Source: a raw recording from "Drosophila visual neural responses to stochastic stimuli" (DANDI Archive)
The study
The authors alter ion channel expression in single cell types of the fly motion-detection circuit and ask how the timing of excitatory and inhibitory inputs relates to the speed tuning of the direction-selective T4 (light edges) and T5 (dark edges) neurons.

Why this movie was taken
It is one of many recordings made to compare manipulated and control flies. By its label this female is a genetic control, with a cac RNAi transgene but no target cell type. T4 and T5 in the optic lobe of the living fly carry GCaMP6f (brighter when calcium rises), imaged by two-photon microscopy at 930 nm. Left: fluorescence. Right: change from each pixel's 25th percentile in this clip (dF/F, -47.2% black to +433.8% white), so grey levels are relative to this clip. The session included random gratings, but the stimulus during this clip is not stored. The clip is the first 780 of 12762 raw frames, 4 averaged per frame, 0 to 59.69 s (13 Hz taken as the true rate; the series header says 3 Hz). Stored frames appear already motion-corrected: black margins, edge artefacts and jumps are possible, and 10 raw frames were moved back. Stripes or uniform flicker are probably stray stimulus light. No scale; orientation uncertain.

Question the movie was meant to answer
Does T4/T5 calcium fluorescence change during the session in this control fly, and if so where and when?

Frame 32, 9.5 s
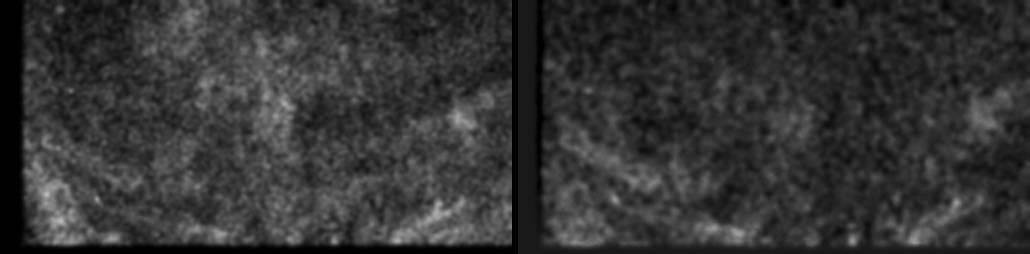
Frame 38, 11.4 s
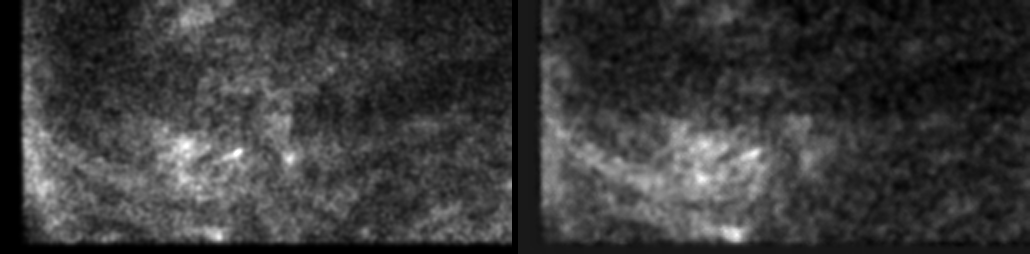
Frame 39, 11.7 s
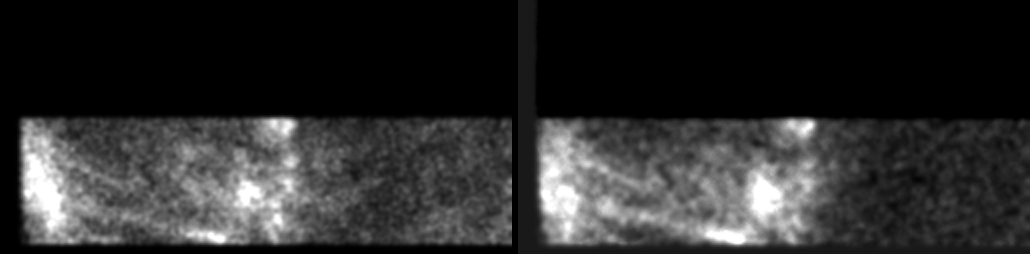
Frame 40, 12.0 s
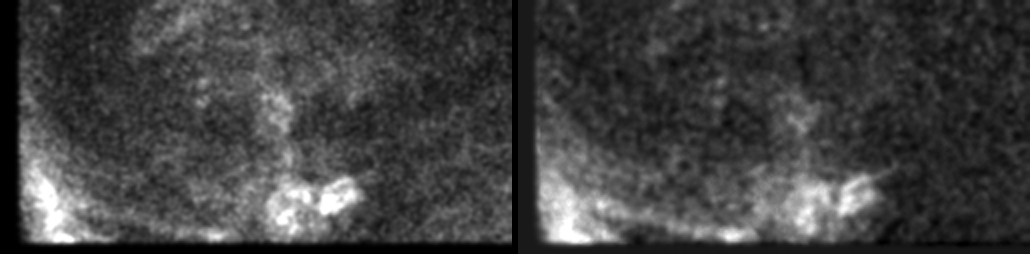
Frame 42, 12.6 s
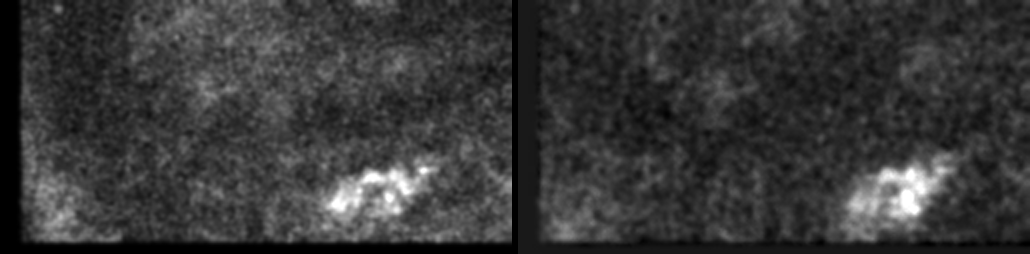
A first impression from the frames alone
The inward bout looks like the outward bout played roughly backwards, including sites the notes treated as outside the sweep. Frames: the first outward bout lights the lower oblique strand and side-border patch (8.3-9.5 s), then the upper edge and far corner (11.1-12.0 s), then the strip toward the side border (12.0-13.2 s). The first inward bout starts at the border and strip (32.6-34.2 s), then lights the far corner (34.2-34.8 s), the upper edge (35.1-36.3 s), and the lower oblique strand with the side-border patch (34.8-37.2 s). Each takes a little under 5 s. Inference: one variable, probably edge position in the visual field, may order nearly all sites, with more than one map of that space in the plane (for example dendrites and terminals in different neuropils). The mirror is imperfect: the upper edge is about 1 s and the far corner about 0.7 s off exact reversal, which could reflect calcium lag, subtype preference or receptive-field offsets.

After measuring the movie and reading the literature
Return sweep only partly mirrors the outward sweep
When a bright or dark edge probably crosses the screen one way and later comes back, about seven in ten responding patches of the fly's motion-sensing tissue light up at roughly mirrored times, not far above a scrambled-map control, and the lower-right and side-border patches mostly do not.

Two needed tests come first. Alignment to a stimulus log cannot be run, because none is stored. The test on the sites that make this finding distinctive came out against it: for the first outward and first inward sweeps, only 2 of 44 lower-right and border blocks peak within 0.9 s of mirrored time (15 of 58 after subtracting a stray-light estimate).

What is seen is a moving calcium band that crosses the tissue four times, twice left to right and twice right to left, about 12.1 s apart. Nearly the same onsets occur in all six flies, so the bands are stimulus-driven. Played backwards, the first inward sweep resembles the first outward sweep more than played forwards in 6 of 6 flies, two marginally. Same-direction sweeps match forwards in 6 of 6 flies for one pair and 5 of 6 for the other.

Most blocks are mirrored, but this says less than it seems. In this fly 490 of 686 blocks fit (71%), against a 95% chance level of 67% for shifted maps; off the strip 359 of 489 fit. The claimed pair passes this test in 5 of 6 flies, but the other opposite pairs in only 3, 2 and 1 of 6. Far corner, left edge and upper spot fit (sums 5.2, 5.2 and 5.5 s), yet as mid-sweep sites they would fit almost anyway. Off-strip peak order is not significantly reversed for pair 1-3 (rho -0.18, p 0.26) or 2-4 (-0.04), but is for 1-4 and 2-3 (-0.49 each, p 0.007). On the left half, pair 1-3 is even slightly better forwards (0.30 vs 0.25).

The side-border patch peaks at 9.5 s outward and 32.9 s inward, not near 36.6 s. The low strand is early in the first outward sweep and late in the second. For the second pair its corner does mirror (11 of 14 blocks). A second map, perhaps through the known chiasm inversion (PMC6797552), is possible, but no travelling wave was seen along it.

Screen light leaking into dim pixels suggests alternating light and dark edges; this, the cell subtype and the neuropil are inferred.

Data handling cannot make bands that recur in six flies. Four-frame averaging limits timing to about 0.3 s, one plane is projected over mixed structures, missing rows in frames 35 and 39 blur the upper edge, and the 60 s excerpt gives each condition essentially once. Baselines taken within the clip affect amplitude more than order.

Retinotopic T4/T5 edge responses with opposed layers are known (PMC8769539). The source paper could not be opened.

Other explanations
1. Spontaneous waves: about 1%; shared timing in 6 of 6 flies.
2. Stray light alone: about 2%; it adds a diffuse offset, but narrow bands reach dF/F 2-3. Subtracting it changes the counts moderately (lower-right/border 2/44 to 15/58) and not the conclusion.
3. Motion or focus: cannot make the repeated bands; about 10% that it shapes the far corner and upper edge near 10.5 and 11.7 s, where frames jumped.
4. One position variable for nearly all sites: about 7%; 2 of 44 lower-right/border blocks fit for pair 1-3.
5. A second, differently oriented map at the lower right: about 30%. For: the low strand is early out and later in for the inferred light edges, late out and early in for dark edges; the chiasm inversion is known. Against: no clean travelling wave along the strand, the light-edge return is about 2 s too early, 1-3 hits in the corner are 1 of 21.
6. Mixed bundles, held light responses and subtypes without a second ordered map: about 50%; activity is held at 13-26 and 33-38 s.

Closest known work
Nearest opened: PMC8769539 (passages): GCaMP6f in T4/T5 terminals, ON and OFF edges in eight directions, receptive-field mapping, retinotopic terminals, layers A and B with opposite horizontal tuning. Same: cells, indicator, edges, map. Left as new: only the block-by-block time-reversal comparison, not seen in the passages read, which is a consequence of retinotopy.
PMC5047565 (opened, passages): topographic T4/T5 terminal maps for four directions; gratings, not edges.
PMC6797552 (opened, passages): anteroposterior inversion between medulla and lobula, T4 fibres between medulla and lobula plate; anatomy only.
PMC5582866 (not opened; abstract): T4 ON, T5 OFF, four subtypes each.

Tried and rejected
Tests the claim needs: reversed vs forward similarity (run); peak-time regression with shifted-map null (run); mirror-hit counts with stray-light subtraction and stricter threshold (run); alignment to a stimulus log and all 12762 raw frames (cannot be run). Low strand and border show no reversed-play advantage for 1-3 (0.15 vs 0.18). Kymographs along the low strand showed no clean inverted wave in main or other2. The early low-strand response does return in sweep 5 (onset 57.2, peak 58.5 s). An earlier draft said this site was early with light edges only; sweep 4, inferred dark, is also early, so that is withdrawn.

